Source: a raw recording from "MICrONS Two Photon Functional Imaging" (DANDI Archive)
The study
The MICrONS project imaged excitatory neurons in about a cubic millimetre of one male mouse's visual cortex (P75-P81), at the junction of primary visual cortex and three higher visual areas, then reconstructed the same tissue by electron microscopy to ask how visual responses relate to synaptic wiring.

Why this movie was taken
It is one of many planes collected to sample neuronal responses throughout the volume; it was not chosen for any event. The mouse is awake, head-fixed on a treadmill, with stimuli in its left visual field. Single panel: two-photon fluorescence of GCaMP6 in excitatory neurons (brighter as calcium rises with firing), one plane 395 µm deep, 1100 x 620 µm, 2.5 µm per pixel. 188 frames, about 0.32 s apart, 0 to 59.38 s; each averages 2 raw frames, with light smoothing and fixed contrast. No motion or bleaching correction; orientation may be rotated or mirrored. Area borders are not marked. Screen: shifting wavy stripes to 3.8 s, 3.9-18.9, 19.0-33.9 and 34.0-49.0 s; sports video 49.1-59.1 s; rendered 3D scene from 59.2 s. Treadmill speed stayed near zero (3 s means at most 0.2 cm/s); mean pupil radius ranged from 25 to 72 camera pixels.

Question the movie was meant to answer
Which cells or regions change brightness, when, and is there any relation to the stimulus, pupil size or movement?

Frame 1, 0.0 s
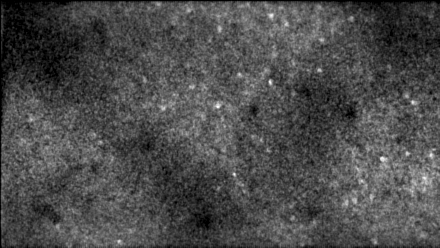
This plane cuts through living mouse visual cortex at a depth probably near the border of layers 4 and 5: in mice imaged to match this volume, planes at 325 and 400 µm were assigned to layers 4 and 5 (PMC11981947). Excitatory neurons here combine thalamic input with dense local circuits. When a neuron fires, voltage-gated channels admit calcium, which binds GCaMP6 and raises its fluorescence. The signal rises quickly, then decays over a good fraction of a second or longer, so it reports recent bursts better than single spikes. In other recordings, cortical excitatory cells fire sparsely and selectively, with responses scaled by arousal, for which pupil size is a proxy. Here the shifting stripes, then the video, will test which cells follow the visual input and which follow internal state. Because the mouse barely moves its treadmill, running can explain little.

At the start, during the stripes, a few dozen cell-body-sized spots stand out from a diffuse glow of unresolved dendrites and axons, the neuropil. Most somata blend into that glow, as expected if they are quiet. The bright ones may be firing or may simply hold more indicator; one frame cannot separate these. Small dark gaps, including the elongated one in the close-up, are probably blood vessels, which lack GCaMP. The broader dim zones are probably shadows of vessels above, so regional brightness should not be read as activity.

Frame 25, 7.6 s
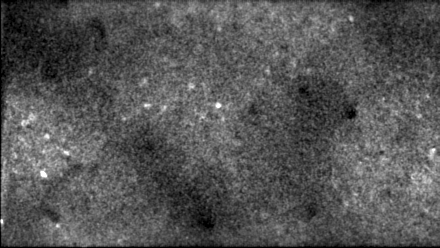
Different neurons are now carrying the activity. Most of the cells bright at the start dimmed within about 2.5 s, which suggests they had been firing recently and were not simply rich in indicator. Two neurons near the upper edge light up by about 3.8 s, too early to answer the new stripe sequence of 3.9 s. The bright pair of cells near mid-field then separates. One stays dark, while the other fades by 2.5 s, starts to relight at 4.1 s and regains its earlier brightness by 4.8 s, as expected of a neuron firing in separate bursts; its second onset comes soon enough after the switch to be a visual response, though one case cannot show that.

The surrounding neuropil dims, then recovers after 3.9 s. From about 6.4 s, several neurons within roughly 150 µm of each other at the left of the plane brighten in sequence over a brighter neuropil. One goes from indistinct to the brightest cell there in about a second, probably a strong burst. Neighbours may share retinotopic input, so stripes reaching their receptive fields could recruit them together. Rising arousal is a real alternative, since the pupil widens over these seconds, but the left neuropil brightens most and the right-hand cells stay mostly dim. Such staggered onsets are not easily explained by tissue movement, which stays under about 1 µm sideways.

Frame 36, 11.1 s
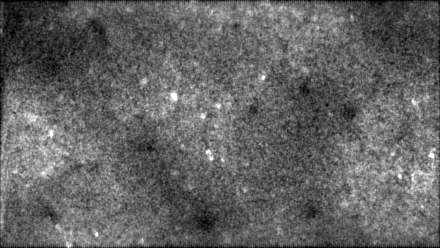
Activity passes to other neurons within one continuous stripe sequence, so this turnover needs no stimulus switch. The left-hand neuron that burst earlier stays bright until about 8.9 s, then loses roughly half its signal by 11.1 s. Calcium being pumped out and unbinding from GCaMP explains part of this tail, but the decline is slow enough that further spikes probably prolong it. At 9.5 s it looks like a ring, consistent with indicator kept out of the nucleus.

As it fades, another left-hand cell goes from background to bright between 10.2 and 10.5 s, and several cells in mid-field and on the right light up within the same half second. In mid-field, the earlier dominant neuron holds until about 10.5 s, then dims, while a cell roughly 110 µm away becomes the brightest and a small cluster to its other side lights up.

The neuropil brightens moderately across the whole plane, left side included, while neighbouring somata rise and fall separately. The pupil is shrinking from its recent peak, so a surge of arousal is an unlikely cause. Differing preferences as the local stripe pattern shifts probably explain the somatic turnover, although spontaneous or network-wide firing could produce the near-simultaneous onsets.

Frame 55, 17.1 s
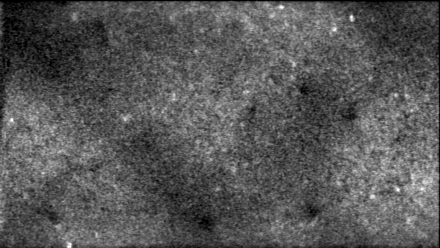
The mid-field group falls quiet while firing moves to scattered cells elsewhere, all within the same stripe sequence. Neuropil first brightens around 12.1 s, especially on the right, suggesting a brief rise in shared synaptic input or local firing. The small mid-field cluster fades by 13.0 s, whereas the dominant neuron there declines more slowly, nearly merging with the neuropil by 15.2 s. That long tail probably includes further spikes as well as calcium clearance.

On the right, the cells near the edge lose signal by about 14 s, while another neuron lights up from 13.0 to 15.2 s, so neighbours do not follow one common drive. Toward the upper right, one neuron brightens at 13.0 s, dims, then brightens again, probably in separate bursts, and by 17.1 s two others nearby are bright.

The neuropil is dimmer by the end, consistent with reduced network activity or arousal. But vessel outlines also change, so a slight focus shift may hide some cells.

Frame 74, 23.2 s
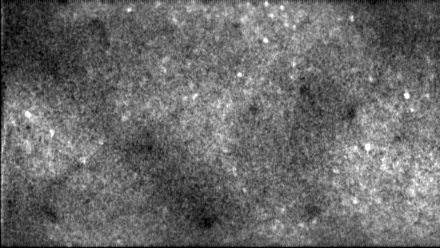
The new stripe sequence, which starts at 19.0 s, is followed by a modest renewal of firing. Few cells stand out at 18-19 s, but by 20.3 s scattered right-hand neurons, a small row near the lower edge and several cells toward the upper right are bright. Recruitment then continues in turn. One right-hand neuron weakens after 21.6 s, while another, about 50 µm away, appears by 21.3 s and stays among the brightest cells through 23.2 s, probably through sustained or repeated bursts. Left-hand and upper cells have joined in by then, over brighter neuropil.

This is the second stripe switch followed by some recruitment, but the case for visual drive remains weak. The early neuropil rise is small and gone by 21.6 s; the larger one begins at about 22.2 s, some three seconds after the switch. Staggered onsets fit cells waiting for their preferred local pattern rather than answering the switch itself, and one right-hand pair was already faintly visible at 19.1 s, probably too early for a visual response to register. The pupil starts to widen from its smallest size, so growing arousal could contribute to the broader late brightening.

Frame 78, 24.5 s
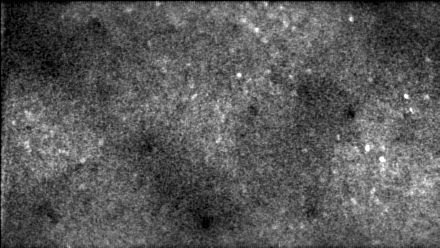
The network is shedding its broad activation while a few neurons keep firing or join in, all within one stripe sequence. On the right, the neuron that had weakened after 21.6 s brightens again from 23.5 s and is among the brightest by 23.8-24.5 s, probably a fresh burst. Its neighbour about 50 µm away, already active, stays bright throughout, so its sustained signal probably needs continued spikes.

The left-hand group moves the other way. One cell fades by about 24 s, while the brightest shrinks to a ring around its nucleus and is nearly lost in neuropil by 24.5 s. A third, beside the dark vessel-like strip, peaks around 24 s and then weakens. Toward the upper right, one neuron fades as another roughly 30 µm away brightens.

Such opposite changes over short distances again favour individual tuning over common drive. The wider neuropil dimming probably reflects less shared input. Lower arousal is a poor explanation, because the pupil is widening as the neuropil begins to dim. In other mice, dilation at rest goes with suppression of low-frequency cortical rhythms (PMC5105162), so a shift out of synchronised activity is possible.

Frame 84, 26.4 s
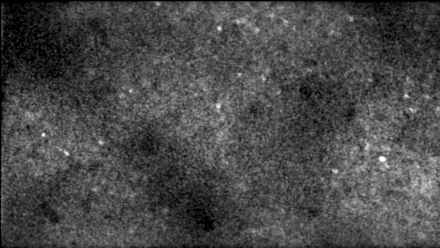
A new set of neurons takes over within the same stripe sequence, even as the neuropil keeps dimming. On the left, one cell jumps from faint at 24.8 s to bright by 25.1 s, probably a short burst, then loses over a third of its signal by 26.4 s as calcium clears. A neighbour about 90 µm away strengthens from 25.1 s and peaks around 26 s, while a third emerges at 25.4 s and is most distinct at 26.4 s. Mid-field and upper neurons also light up, at about 25.4 and 26.0 s.

Others drop out: an upper mid-field cell fades, and one of the right-hand pair weakens steadily. Its partner about 50 µm away, the one that burst near 23.8 s, keeps brightening and now dominates, probably through continued firing.

Sharp somatic signals over a dimming neuropil show that individual cells can burst without broad local activation. The pupil keeps widening here, so arousal is probably rising, but it is not accompanied by a general rise in firing. Staggered onsets fit different receptive fields or preferred patterns, though spontaneous firing remains possible.

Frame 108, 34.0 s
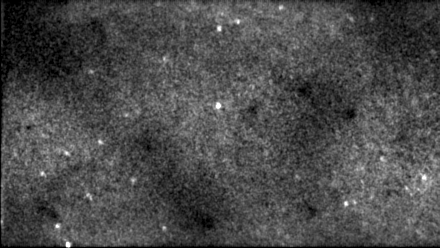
The active set turns over again, ending in a near-synchronous recruitment about a second before the stripes switch. The right-hand neuron that took over near 23.8 s stays bright until about 31.8 s, then declines over the next 1.5 s without vanishing. Calcium clearance alone would not hold a signal that long, so it was probably firing repeatedly until then. As it drops, a cell about 115 µm away lights up at 32.7 s. Lower down, one neuron peaks near 30.2 s, while a neighbour about 25 µm away appears at 32.7 s and overtakes it.

In the upper pair, roughly 50 µm apart, the lead passes back and forth. A mid-field neuron flares at 28.9 s, dims to a minimum near 32 s, and is at its brightest from 33.0 s. Between 32.7 and 33.0 s at least eight neurons on the left, in mid-field and on the right switch on together, one of the largest cohorts so far.

Because this cohort precedes any possible response to the 34.0 s switch, recruitment around a switch is weaker evidence for visual drive than I suggested earlier. Local stripe motion or spontaneous network bursts could both explain it. Arousal is probably high, since the pupil widens throughout, yet the neuropil stays at some of its lowest levels, so wider arousal does not simply raise activity here.

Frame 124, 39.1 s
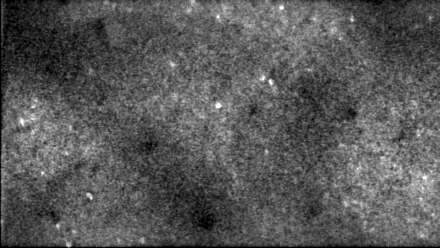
The stripe sequence that began at 34.0 s is followed by gradual loss of the old active set and by staggered recruitment. The upper pair fades, nearly gone by 36.5 s, and two lower-left neurons weaken from about 36.5 s. Around then, neuropil brightens slightly on both sides of the plane and in mid-field, suggesting a little more shared synaptic input. The pupil is close to its widest and barely changes, so arousal is probably high but not surging; visual drive or spontaneous activity fits at least as well.

Within that rise, cells still keep their own timing. Near the right edge, a neuron lights up by 34.9 s about 20 µm from one already active; at 35.6 s it dominates while its neighbour is weak. By 36.5 s the neighbour has rebounded and a third has joined, probably through fresh bursts, before all three decline. A left-hand cell goes from indistinct to bright at 36.5 s. Above mid-field, one neuron appears by 36.5 s, but its partner about 25 µm away becomes bright only by 39.1 s.

The dominant mid-field neuron persists throughout, too long for one burst, so it probably keeps firing.

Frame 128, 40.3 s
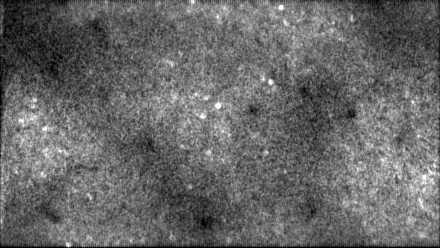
Within the same stripe sequence, neurons around the persistently bright mid-field cell now join in over slowly brightening neuropil, while older members of the active set drop out. One about 35 µm away is distinct at 39.4 s, weakens, then returns alongside another roughly 60 µm from the bright cell by 40.0 s. A third, about 45 µm away, is faint at 39.7 s and clear at 40.3 s, when a cell further below also stands out. These modest, staggered signals suggest short bursts, probably from shared local or visual input; one cell exciting its neighbours is possible but cannot be shown here.

Above mid-field, one member of the close pair fades while its partner stays bright, again favouring separate firing. The lower-left neuron loses about half its signal between 39.4 and 40.3 s, slow enough for calcium clearance, and a left-hand cell lights up at 40.3 s. Onsets more than 5 s after the switch fit changing local stripes or spontaneous firing better than a switch response.

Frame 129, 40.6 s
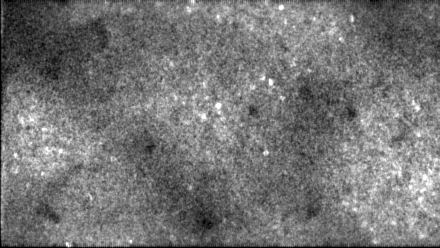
The network steps up into a broad rise in activity that has been building since about 39 s. Within about 0.3 s the neuropil brightens further on the right, the left and toward the upper right, as a burst of shared synaptic input could produce. On the right, two adjoining cell-sized spots near the edge become distinct, and several more appear lower down where few stood out before. Above mid-field, the faded member of the close pair regains signal and another cell lights up roughly 50 µm from its bright partner.

The persistent mid-field neuron stays on, yet one of the cells below it and the recently lit left-hand cell weaken. Sideways tissue movement stays under about 1 µm and the fine texture of the plane is preserved across the step, so movement is an unlikely cause of the broad rise, although a small focus shift could still alter single faint cells.

No stripe switch occurs here. The pupil is shrinking from its widest, so rising arousal is also an unlikely cause. Local stripe motion and spontaneous synchronous activity remain possible; in other mice, low-frequency cortical activity is enhanced during pupil constriction (PMC5105162).

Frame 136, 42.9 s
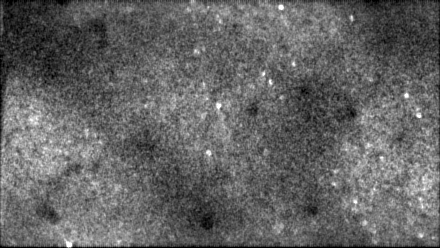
The broad rise peaks near 41.9 s and then subsides, leaving a new set of neurons active. Neuropil stays bright through about 42.2 s and then dims on both sides and above mid-field, so shared input probably rose for about two seconds. The pupil is shrinking steeply over these seconds, so this was probably not a surge of arousal.

Between 41.3 and 41.9 s, neurons far apart become distinct: two right-hand cells about 60 µm apart, one below mid-field and one toward the upper right. They remain clear as neuropil fades, as expected of somatic bursts with slow calcium clearance or continued spikes. Meanwhile, a cell about 45 µm from the persistent mid-field neuron fades gradually, while that neuron stays bright.

On the left, one cell bright until 41.3 s is lost by 41.9 s, and others light up and weaken by 42.9 s. Above mid-field, one of the close pair is lost by 41.3 s, and a different spot only about 12 µm from it lights up at 41.6-41.9 s beside the still bright partner. They are probably two adjacent neurons taking turns, which again favours separate firing within a shared rise. No stripe switch occurs here.

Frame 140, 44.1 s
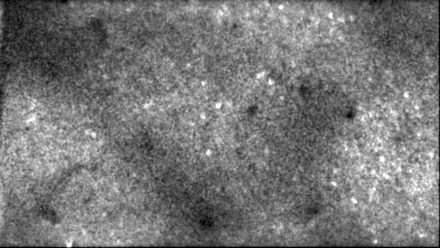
The network enters a second broad rise, about a second after the last one subsided. Neuropil brightens most on the right, building from about 43.2 s to 44.1 s, with weaker gains toward the upper right and mid-field, probably from renewed shared input and local firing. There is no stripe switch, and the pupil is now small, so local stripe motion or spontaneous synchronous activity is a likelier driver than rising arousal.

Individual neurons still diverge. Of the right-hand pair about 60 µm apart, one fades from 43.2 s while the other declines more slowly. Lower on that side, two cells about 35 µm apart light up between 42.9 and 43.5 s, as expected of new bursts. Above mid-field, a cell appears beside one of the close pair from 43.2 s, and a cell about 45 µm from the persistent mid-field neuron becomes distinct again.

The neuron below mid-field loses over a third of its signal at 43.8 s and partly recovers by 44.1 s. A small focus shift or noise could produce a dip that brief, so it need not mean a pause in firing.

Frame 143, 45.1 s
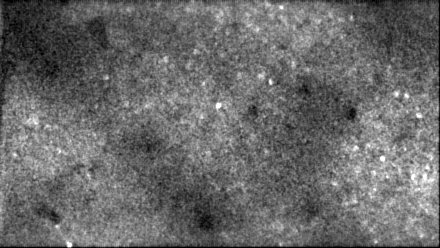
The second broad rise is ending, and firing on the right passes to another set of neurons. Neuropil there dims from about 44.5 s, and on the left too, consistent with falling shared input. Near the right edge, one neuron jumps from background to bright at 44.5 s, and another about 30 µm away becomes distinct at 45.1 s. Higher on that side, a cell that had faded brightens again at 44.8 s, and by 45.1 s another has joined a cell already active about 25 µm away. These staggered onsets against fading neuropil probably reflect individual bursts rather than common drive.

The cell below mid-field halves its signal over the second, plausibly through calcium clearance. A lower right-hand neuron also weakens gradually, over about 1.5 s, at a speed that clearance alone can explain. The persistent mid-field neuron and one brighter right-hand cell stay strong, probably through continued firing. No stripe switch occurs here.

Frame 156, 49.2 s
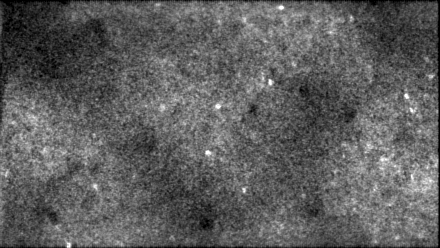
The network goes through a third broad rise without a stripe switch, then quiets before the video begins. Neuropil brightens on both sides from about 46.0 s, peaks near 47.0 s and dims by 48.6 s. The three crests follow one another at about 2 to 3 s within one raised period, all while the pupil is small or shrinking, so spontaneous synchronous activity is more plausible than repeated surges of arousal; local stripe motion remains possible.

Below mid-field, a neuron about 120 µm from the persistent cell relights by 45.7 s and stays bright after the neuropil dims, probably through continued spiking. Another farther down emerges at about 45.7 s, dips near 47.6 s and is strongest at 48.3-48.9 s, probably in two bursts. Above mid-field, one cell peaks around 47.0 s and fades.

On the right, the dominant neuron holds until 47.9 s, then declines over about a second, consistent with reduced firing and calcium clearance. Higher up, one cell persists while its neighbour about 60 µm away fades.

The video has been on for only about 0.1 s, too briefly for GCaMP to show a clear response, so this quieting cannot be attributed to it.

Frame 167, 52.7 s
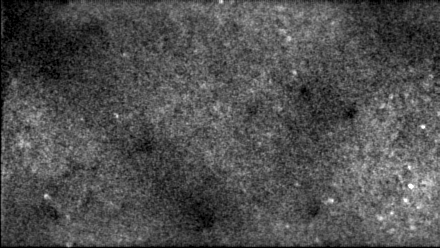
A new set of neurons switches on within about 0.4 s of the sports video starting at 49.1 s, the clearest stimulus-linked change so far. At 49.5 s three neurons rise from near background in a single frame: the main cell of a right-hand cluster, one about 90 µm above it, and one some 750 µm away, left of mid-field. Such simultaneous onsets across the plane suit visual drive plus the GCaMP rise, probably because the video carries motion or contrast these cells prefer. The long-persistent mid-field neuron and its partner about 140 µm away do not vanish at once: they decline from 49.5 s to about a third by 51.4 s, as expected of calcium clearing once firing falls.

Responses then diverge. The cluster's main cell stays bright through 52.7 s, probably through continued firing, as its neighbours about 50 µm away fade. The neuron above dims gradually to about half, another nearer the edge is bright from about 50.2 s, and lower cells join by 51.1-52.1 s, perhaps as the video scene changes. Right-hand neuropil brightens to a peak near 51.1 s, then dims.

One transition cannot exclude spontaneous bursts, since a cohort of similar size lit up at 32.7-33.0 s without a switch. The fine texture of the plane also starts to change after 49.5 s, so a slow focus shift may add to the turnover.

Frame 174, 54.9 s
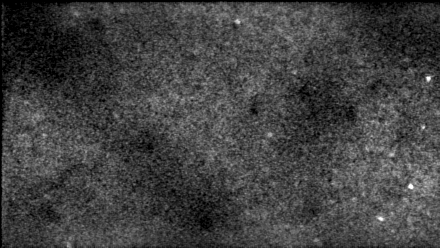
Within the sports video, the right-hand group narrows from many moderately active neurons to a few strongly firing ones. Four or five cells below the cluster's main cell are still distinct at 53.3 s but almost all are lost by 54.3 s, while right-hand neuropil gradually dims, consistent with less shared input. One member of that group, about 110 µm from the main cell, instead brightens sharply by 54.0 s, probably from a burst, and weakens only slightly by 54.9 s. Fine neurite-like processes appear beside it at 54.0 s only, so a brief focus shift probably exaggerates the turnover.

The main cell remains bright almost six seconds into the video, probably through continued firing. Its upper neighbour declines, while a neuron about 120 µm farther up near the edge is bright by 54.6 s. A cell near the upper border joins by 54.3 s as left-hand cells fade. Changing video content could select these neurons, but their separate onsets fit spontaneous bursts too. The pupil is widening as the neuropil falls, so arousal is probably rising without lifting activity overall.

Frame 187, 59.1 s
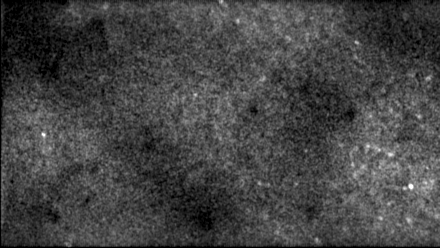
The right-hand network shifts from a few strongly firing neurons to a larger, mostly weaker group, still within the sports video. The lower neuron that burst near 54 s is largely lost by 57.5 s, while the one near the right edge fades gradually through 59.1 s, consistent with reduced firing and calcium clearance. The cluster's main cell remains bright ten seconds into the video, so it probably keeps firing.

Activity then appears in a local row: one cell emerges by 56.2 s and peaks near 57.2 s, and spots about 40 and 70 µm away join by 57.8-58.4 s. By 59.1 s the first has faded, while a neuron about 130 µm from it, one of those lit at the video's start, brightens again. Changing video content could recruit these neurons in turn, as could local spontaneous activity; the order does not show synaptic transmission.

Neuropil brightens on the right from about 57.8 s, and a left-hand cell strengthens steadily from about 54 s. The pupil keeps widening, so rising arousal may contribute here, although earlier dilations accompanied dim neuropil. Fine beaded, dendrite-like processes come and go, however, so some spots may be neurites, with focus adding to turnover. The rendered scene has not begun.

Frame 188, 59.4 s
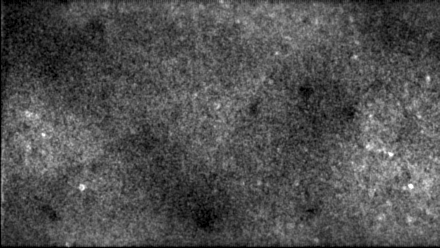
The left-hand network lights up abruptly as the movie ends, about 0.2 s after the rendered scene begins. One lower-left neuron goes from indistinct to bright within one frame, a ring of GCaMP around its dark nucleus, as expected of a strong burst. About 160 µm away, the left-hand cell already active stays lit but weakens slightly, while a patch of cells or processes roughly 60 µm beyond it brightens, along with the surrounding neuropil.

Visual latency plus GCaMP rise could just fit this delay, so an early response to the scene is possible. But right-hand neuropil was already brightening before the switch, which fits rising arousal or the end of the video equally well. Vessel outlines change in mid-field and spots near the upper border swap, so a focus shift may also have revealed some cells. With no later frames, these causes cannot be separated.

The right-hand cluster's main cell remains bright across the switch, but its slow calcium decay means this need not be new firing.

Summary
Excitatory neurons in this plane, probably near the border of layers 4 and 5, combine thalamic and local input. GCaMP reports their bursts as a fast rise and slow fall, while neuropil reflects summed activity in fine processes. Firing was sparse, and the active set kept turning over. Most initially bright cells faded within about 2.5 s. Left-hand neurons were recruited from 6.4 s, mid-field cells by 11.1 s, and scattered right-hand and upper cells after 20 s, with neighbours often changing in opposite directions. A few neurons stayed active far longer, probably by firing repeatedly: one on the right from about 24 to 32 s, and a mid-field cell strongly from about 33 to 49.5 s. At least eight neurons lit together at 32.7-33.0 s without a switch. Neuropil swelled broadly near 12 s, at 20-24 s, and most strongly from 40 to 48 s, with crests at 41.9, 44.1 and 47.0 s. Within 0.4 s of the video's start at 49.1 s, three widely separated neurons lit in one frame, and the mid-field cell then faded over about 2 s. A lower-left neuron lit abruptly at 59.4 s.

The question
The movie answers this partly. It shows clearly which cells changed and when: compare 0.0, 24.5, 40.3, 49.2, 49.9 and 59.4 s. The best case for a stimulus link is the video onset. Here the fine pattern of brightness turned over fastest just after it, while the three stripe-to-stripe switches left turnover at its usual level. In four other recordings of this mouse, turnover also tended to be high when one kind of stimulus replaced another, though not at every such change. Against this, the 32.7 s cohort preceded a switch, large changes occurred within sequences, and the plane's texture began to change after 49.5 s, so focus may contribute. The 59.4 s event came too close to the end to assign. Pupil size ran opposite to the broad neuropil level: neuropil was low during the long dilation from about 24 to 36 s and the late one from 52 s, and high while the pupil was shrinking or small, near 12 s and from 40 to 48 s (correlation of 3 s means -0.56, or -0.85 with the pupil trailing by 3 s). With only two or three slow cycles this could be chance; two of the four other recordings show the same opposition and two do not. It does argue against arousal surges as the cause of the 40-48 s rises. Treadmill running explains little, since speed stayed near zero. Sideways movement stayed under about 1 µm, but small focus shifts may blur some onset times.

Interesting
First, a mid-field neuron and one about 140 µm away were both bright at 0.0, 40.3 and 49.2 s, both quiet at 24.5 and 59.4 s, and both faded together after the video began. They may share stimulus preference or belong to a recurring ensemble. Confidence is low to moderate, because they separated soon after the start. Correlating their motion-corrected traces over the whole scan, then checking shared inputs in the electron microscopy, would test this.

Second, the 40-48 s swell, with crests 2 to 3 s apart, came as the pupil shrank from its widest. In other mice, low-frequency cortical activity is enhanced during constriction (PMC5105162), and arousal can hyperpolarise visual areas (PMC5883328), so this may be synchronised spontaneous activity as arousal falls. Changes in blood volume can also alter two-photon brightness, but in other mice an activity-independent marker changed by only about 1% (PMC12119086), far less than this swell. I am moderately sure the swell is real, but unsure of its cause. Aligning neuropil with the full pupil trace, and recording with a grey screen, would separate these.

Third, some neurons stayed bright for 8 to 16 s while neighbours turned over, which suggests strong sustained drive or higher intrinsic excitability. Confidence is moderate. Repeated identical stimuli and targeted electrical recording could distinguish these from unusual calcium handling.

